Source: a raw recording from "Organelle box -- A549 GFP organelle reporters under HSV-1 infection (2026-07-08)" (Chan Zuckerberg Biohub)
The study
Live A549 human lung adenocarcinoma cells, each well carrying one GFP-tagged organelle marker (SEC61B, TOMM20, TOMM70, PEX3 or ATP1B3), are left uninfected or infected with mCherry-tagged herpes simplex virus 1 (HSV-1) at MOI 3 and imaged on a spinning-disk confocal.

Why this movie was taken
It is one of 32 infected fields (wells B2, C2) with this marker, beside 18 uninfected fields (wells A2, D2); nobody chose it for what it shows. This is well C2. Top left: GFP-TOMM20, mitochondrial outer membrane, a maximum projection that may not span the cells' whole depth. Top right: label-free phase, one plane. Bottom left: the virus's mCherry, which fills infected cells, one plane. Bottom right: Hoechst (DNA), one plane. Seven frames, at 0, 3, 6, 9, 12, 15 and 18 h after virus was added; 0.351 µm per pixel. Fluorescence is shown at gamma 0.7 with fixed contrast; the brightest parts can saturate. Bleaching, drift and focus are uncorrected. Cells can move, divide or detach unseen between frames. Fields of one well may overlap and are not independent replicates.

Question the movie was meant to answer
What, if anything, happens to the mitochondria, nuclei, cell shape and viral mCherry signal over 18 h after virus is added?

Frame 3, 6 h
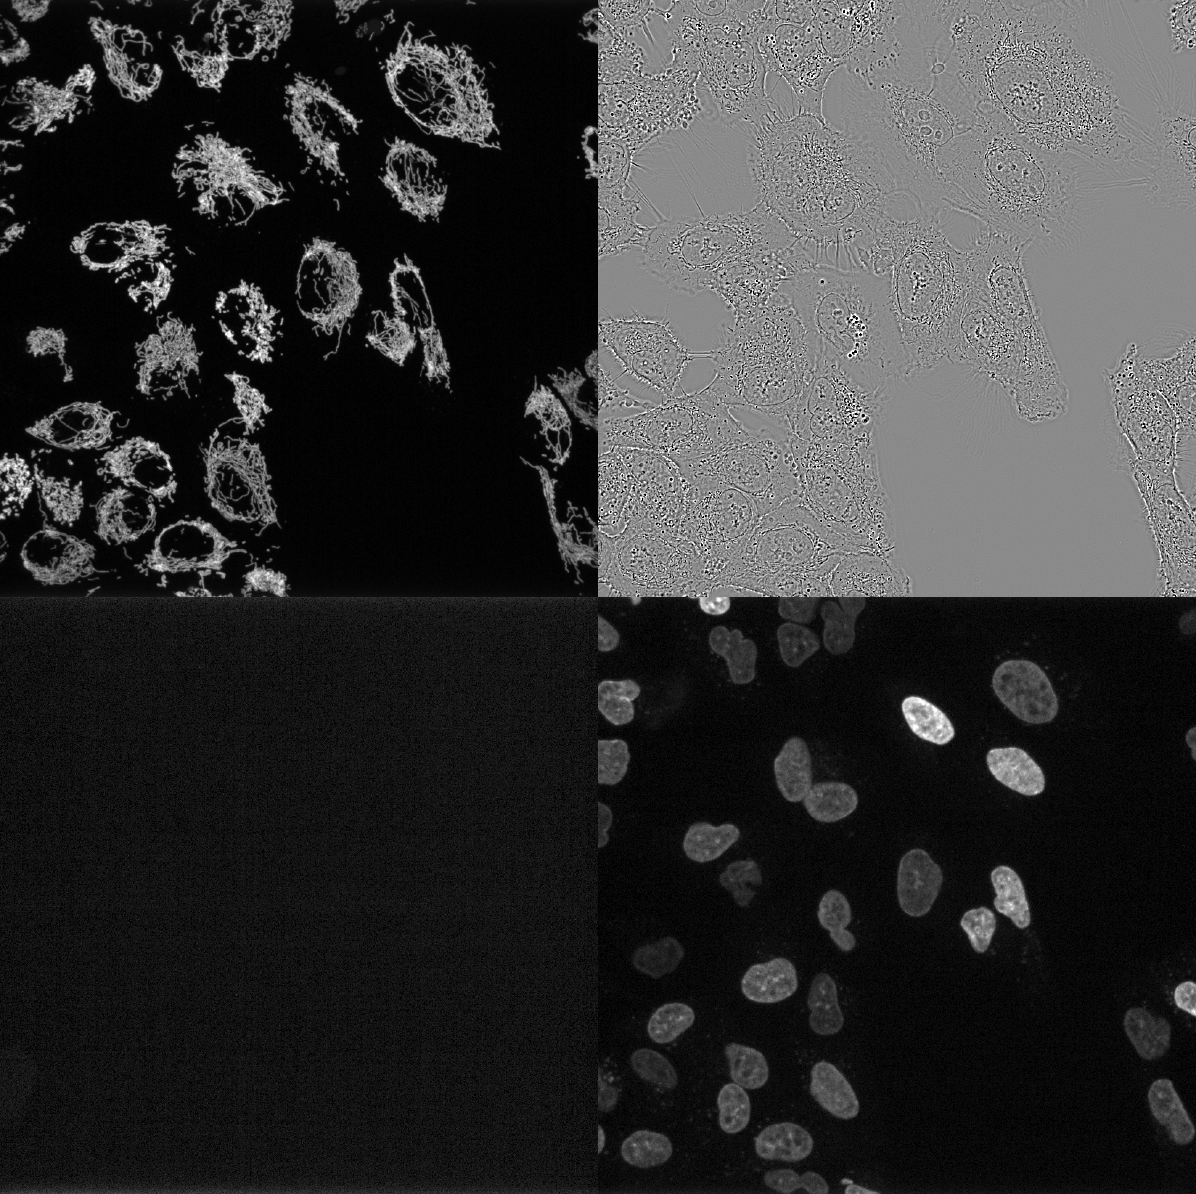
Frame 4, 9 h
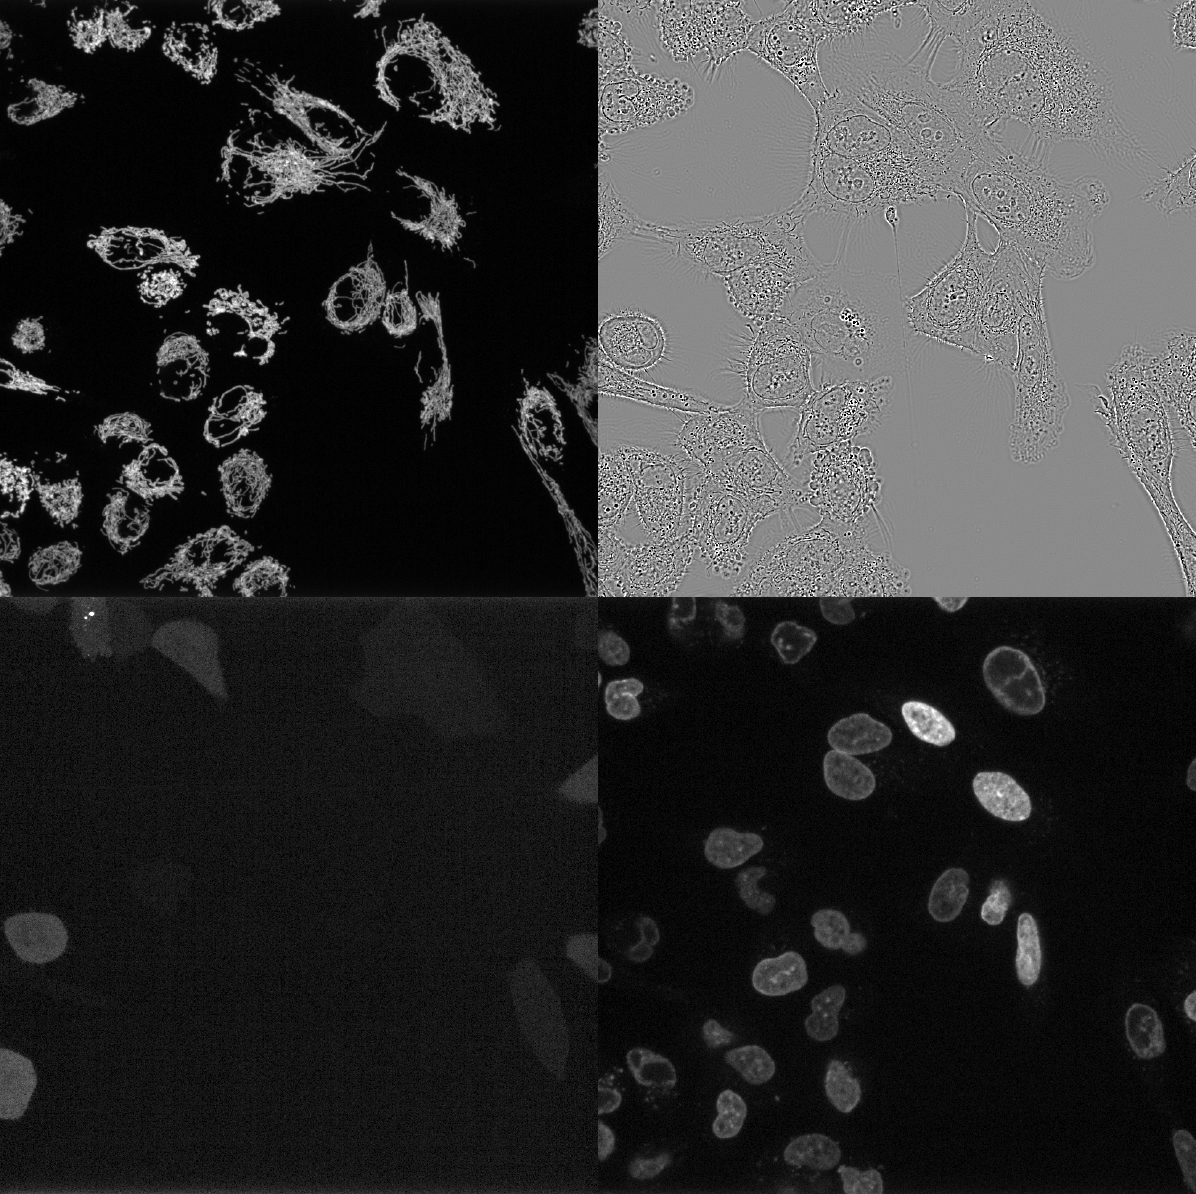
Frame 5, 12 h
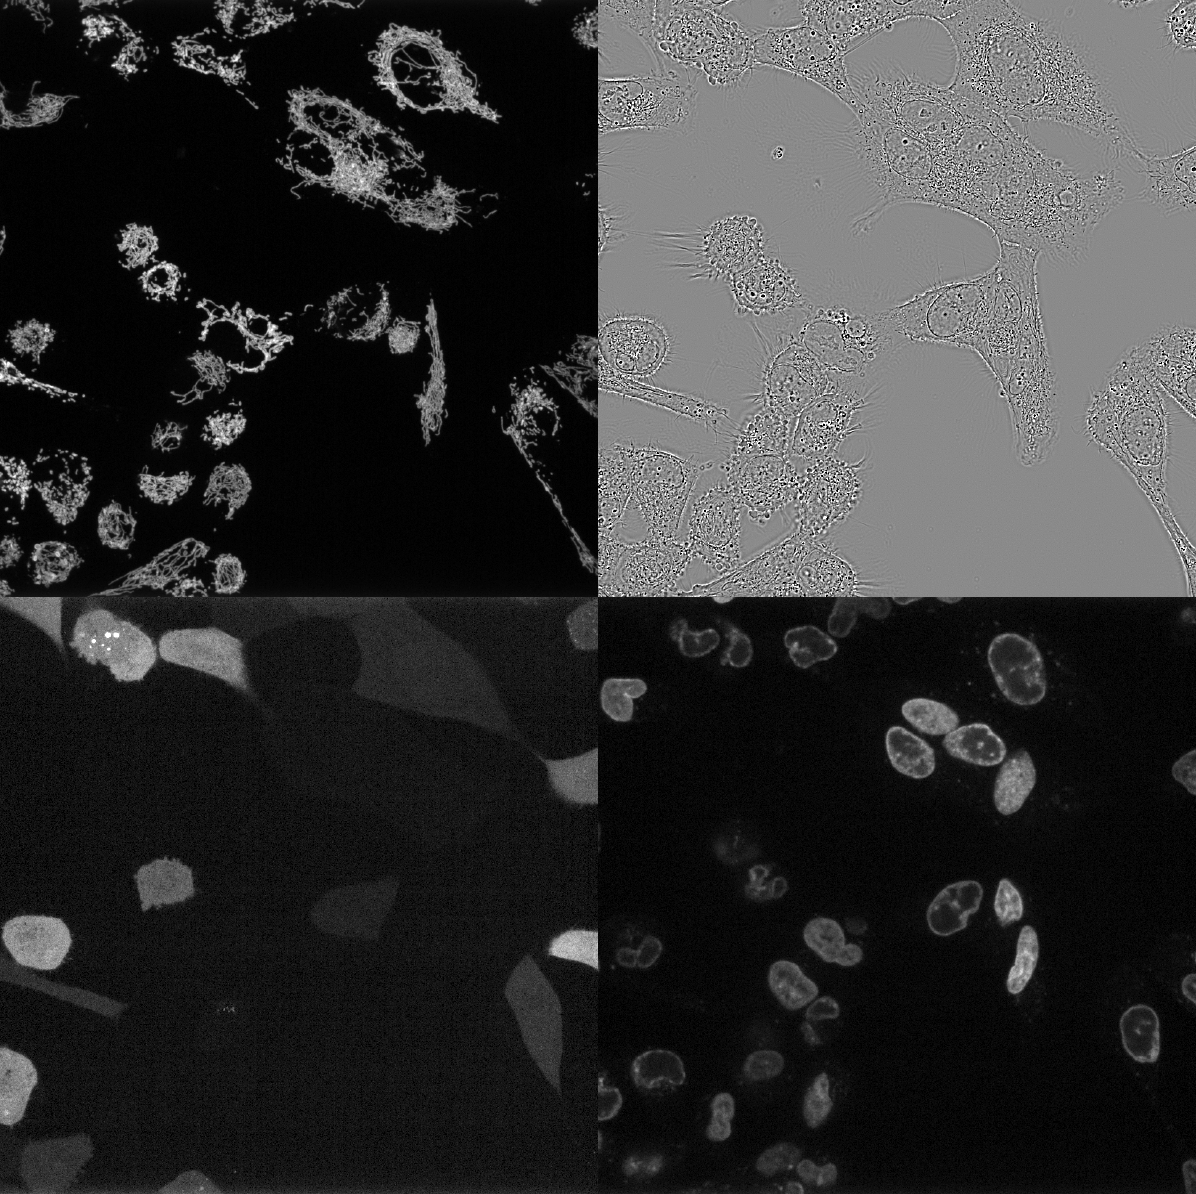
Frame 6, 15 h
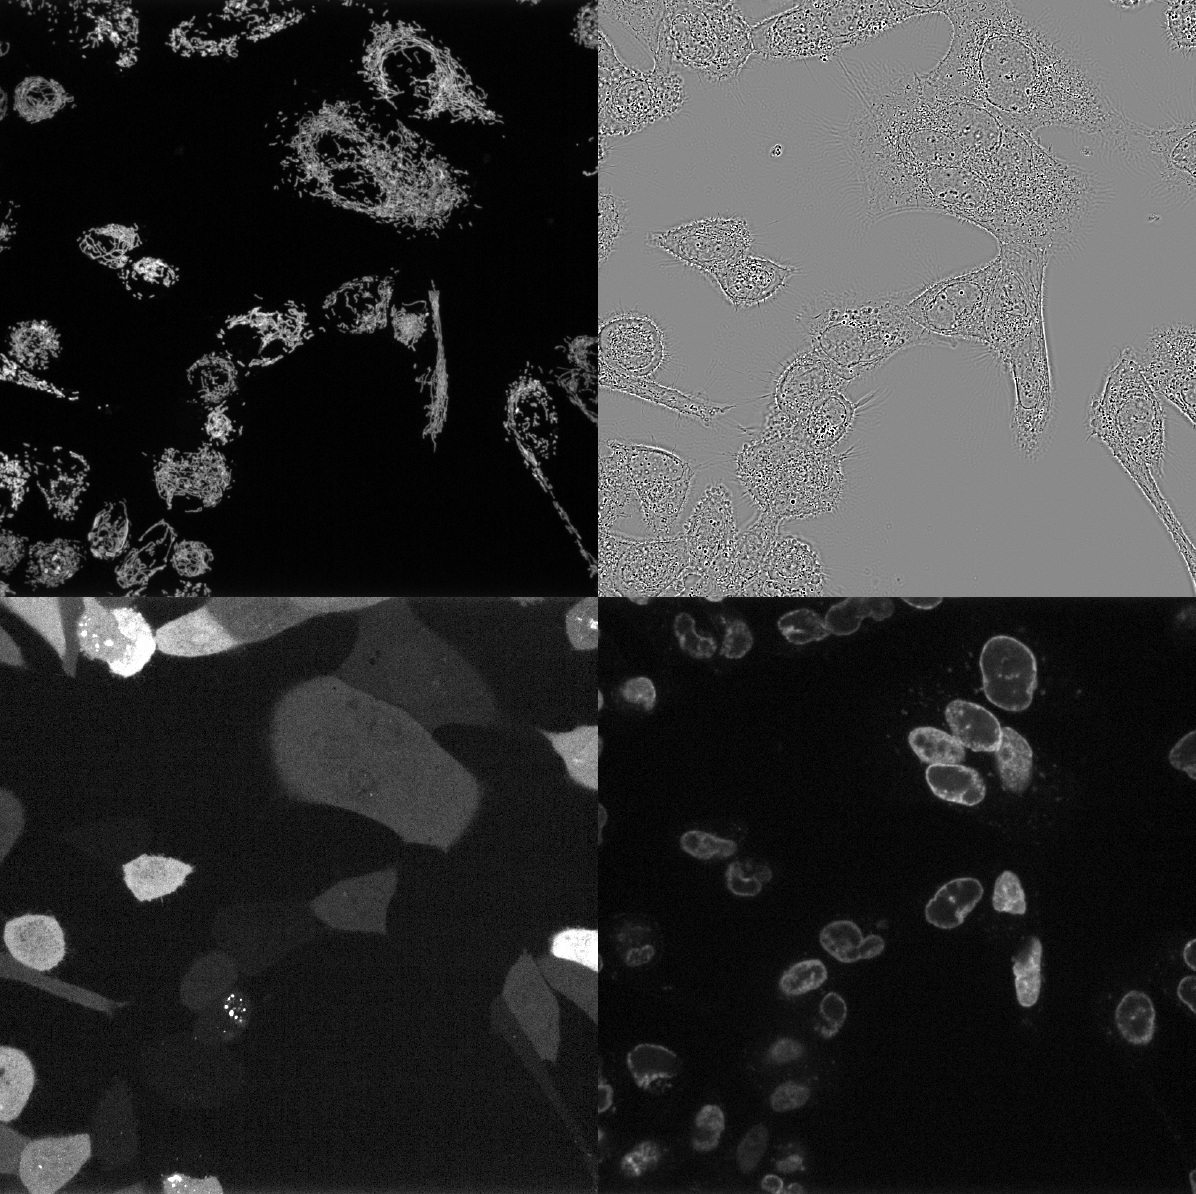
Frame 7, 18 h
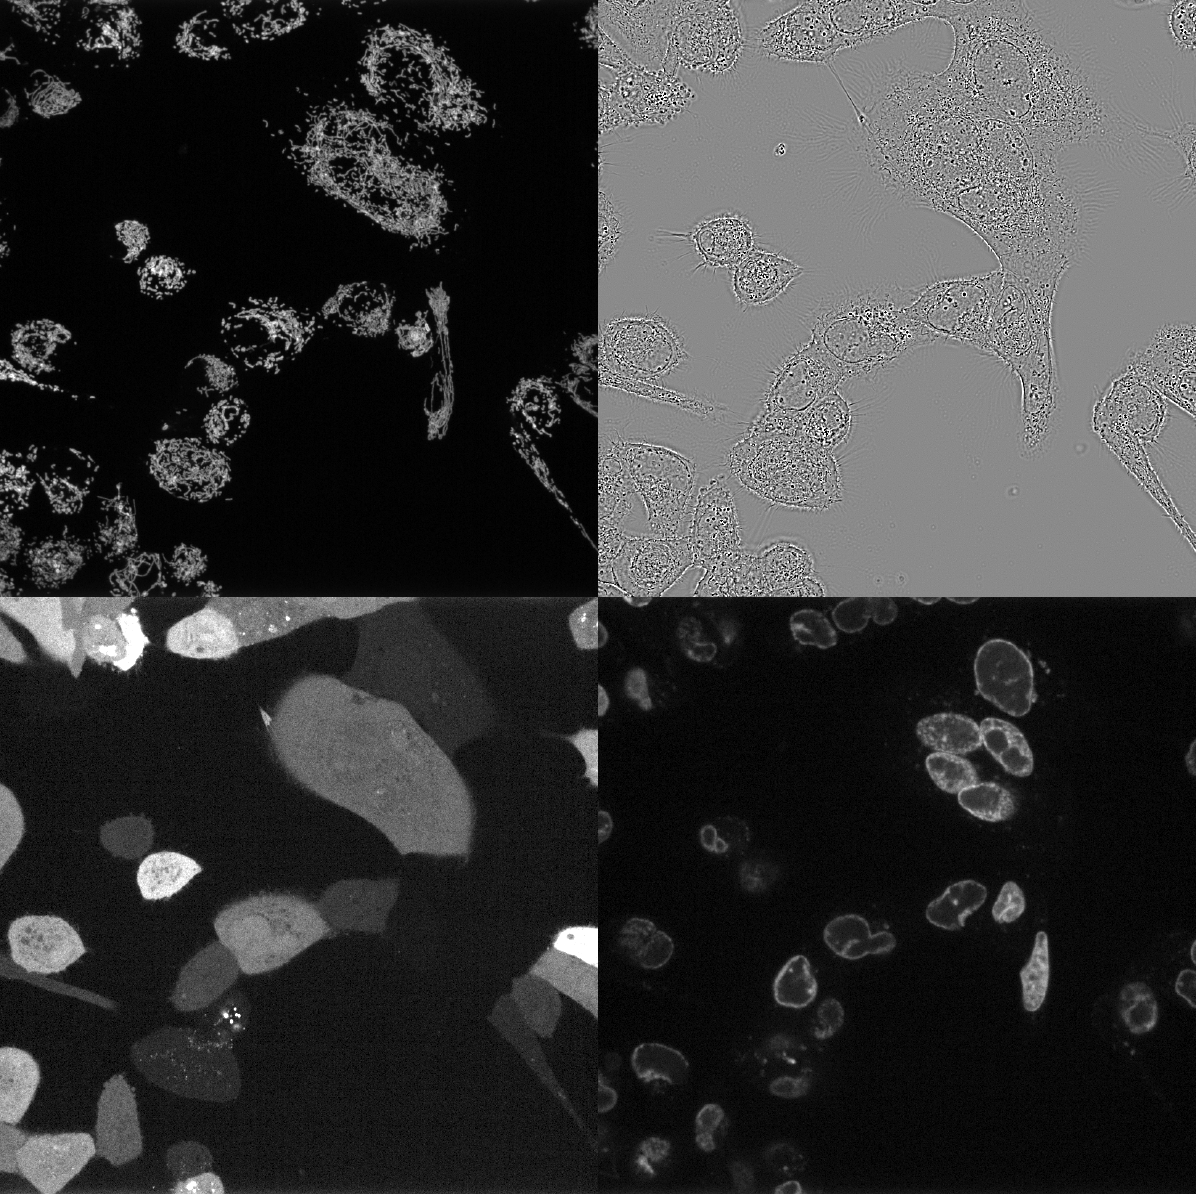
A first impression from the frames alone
Cleared and textured nuclei sit side by side in apparently common cytoplasm. Seen: at 12 and 15 h two nuclei have emptied interiors, chromatin rims and bright spots, while two keep textured chromatin, although mCherry is even around them. Inference: if the cytoplasm is shared, diffusible viral proteins made there do not remodel all nuclei at the same pace. Remodelling may need viral genomes inside that nucleus, so a syncytium would be a natural test of nucleus-autonomous infection.

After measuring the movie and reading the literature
Nuclei in a virus-fused cell empty at different times
When neighbouring herpes-exposed lung cells apparently fused into one cell with four nuclei, two nuclei were emptied of chromatin by 12 h while the other two still looked ordinary, and by 18 h all four had cleared areas.

No test of mechanism could be run: viral DNA, viral replication proteins and membranes are unlabelled, and Hoechst is one plane. What follows concerns timing and appearance.

HSV-1 replicates in the nucleus, and growing replication compartments push host chromatin to the rim (PMC6832731). The first reader saw two emptied nuclei beside two ordinary ones in what looked like one cell. That holds. At 12 h, 2 of 4 nuclei have 47-55% of their interior cleared and 2 of 4 have 0-2%, at any threshold tried and without saturation. At 15 h the split is 62-72% against 15-31%. In two uninfected movies 0 of about 410 nucleus-frames at 9-18 h pass 40%.

At 9 h the nuclei appear to lie in three cells: a Hoechst-dim binucleate cell and two Hoechst-bright cells. By 12 h they share an outline, and at 15-18 h mCherry is even across them and steps at a touching neighbour. Between 9 and 12 h the bright pair lost 39-47% of its Hoechst while the dim pair gained about half; two unfused bright nuclei did not drop this way. Dye exchange through shared cytoplasm fits, though the total also fell by 22%. At 12 h itself mCherry is too faint to prove sharing.

The cleared nuclei best match the binucleate parent. This parent-of-origin reading rests on one tracked compartment and has evidence against it. Parental mCherry was near background at 9 h. In field_B_2_11, two nuclei that later differed looked alike before fusion, and two discordant nuclei in a second compartment may share a parent.

By 18 h, 4 of 4 nuclei contain cleared areas (42-61%), which the first reader did not mention. The split looks like a lag of a few hours. Side-by-side discordance appears in two compartments of 1 of 3 other infected movies, mostly judged by eye; the other two were too poorly focused to count.

The interpretation is partly supported: shared cytoplasm did not synchronise these nuclei at once. A need for genomes inside each nucleus is untested, since late exposure to diffusible proteins would also give a lag. Focus is a real concern: both textured nuclei have softer edges than the cleared ones, and void scores fell with apparent focus change in two other movies. The projection of GFP may exaggerate mitochondrial mixing.

There is no source paper. Nearest is work on Marek's disease virus, whose syncytia hold nuclei with and without replication compartments, shown with tagged genomes (PMC8877148). What remains new is small: an HSV-1 example in human cells, seen before and after apparent fusion, with later convergence. Labelled viral DNA or ICP8, in z-stacks through fusion, would decide it.

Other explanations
Ranked; not mutually exclusive.
1. Diffusible viral proteins clear every nucleus and the late ones had less exposure after fusion (about 35%). For: convergence by 18 h. Against: one late nucleus shows discrete round voids, which is weak evidence. Not separable here.
2. Identity swap between frames (about 20%). Hurts parent-of-origin and the catch-up of individual nuclei, not the split at 12 h or 4 of 4 cleared at 18 h.
3. Focal plane: a slice grazing a marginated nucleus looks textured (about 15% for the whole effect, likely part of it for D). For: D has soft edges (0.17 against 0.34-0.36) and no clear phase outline at 12 h; A's edge (0.25) is also softer than the cleared nuclei. Against: A shows nucleolus-like bodies in phase and D's area is near full size.
4. Overlapping or tightly apposed cells, not fusion (about 10%). A fine membrane cannot be excluded, and mCherry is too faint at 12 h to test. Against: even mCherry later, Hoechst convergence.
5. Hoechst-loaded nuclei resist clearing (about 10%). For: all four nuclei with mean Hoechst >300 at 12 h were textured. Against: no correlation of void with integrated Hoechst (rho -0.12 to 0.04 in two movies), and two relatively bright nuclei in field_B_2_11 both clear.

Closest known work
- PMC8877148 (passages opened), nearest: Marek's disease virus, a related alphaherpesvirus, with tagged genomes. Section 3.5 and Fig. 5: infected and uninfected nuclei inside one syncytium; some have replication compartments, some single dots, some none, while TetR-GFP, a nuclear protein encoded by the recombinant virus, is weakly present in nuclei without compartments. Same: discordant nuclei in common cytoplasm. It goes further on mechanism because genomes are seen. Left as new here: HSV-1 in human cells, a 3-hourly view before and after apparent fusion, and cleared areas in 4 of 4 nuclei by 18 h, in one compartment.
- PMC6832731 (passages opened): HSV-1 replication compartments grow as chromatin marginalises, 6-11.5 h. Same nuclear change; no match for syncytia.
- PMC12262588 (searched inside; no passage matched syncytia or multinucleate). Its abstract says ICP4 fluidises the nucleus.
- PMC13757682 (searched inside): HSV-1 nuclear review; syncytia only in a reference title.
- Search openings only, not opened: PMC5378911, PMC10374626, PMC12818678.
- Lead from memory, not found by search: 1990s work on replication compartment patterns in binucleate versus fused HSV-1 cells; it could reduce the novelty further.

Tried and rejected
- Fixed-threshold inner/rim ratio: biased by nuclear brightness; replaced by a per-nucleus scale.
- Re-segmentation at 15 h merged nuclei a and c (identical values); a check values used.
- In field_B_2_11 segmentation merged the discordant nuclei (pair void 0.40 at 12 h; crescent right pair 0.41 at 12 h), so that repeat is by eye. After splitting at 18 h the pair scored 0.65 and 0.78.
- Void against integrated Hoechst: no correlation. Void against mCherry: rho 0.41-0.66, five of six P below 0.05, so the measure tracks infection, imperfectly.
- Field_C_2_5 and field_B_2_0: void scores fall at 18 h (0.45 to 0.28; 0.39 to 0.23), consistent with focus change, which shows how far focus can move this measure.
- Nucleus b/e scored lower at 18 h than at 15 h (0.62 to 0.52), against steady clearing; focus or a swap could explain it.
- Could the processing have made it? Gamma and downsizing do not turn a textured nucleus into a hollow one beside others in the same frame. The single Hoechst plane could soften or fake texture. The GFP maximum projection can exaggerate mitochondrial mixing. Three-hour sampling hides the fusion and the nuclear paths.

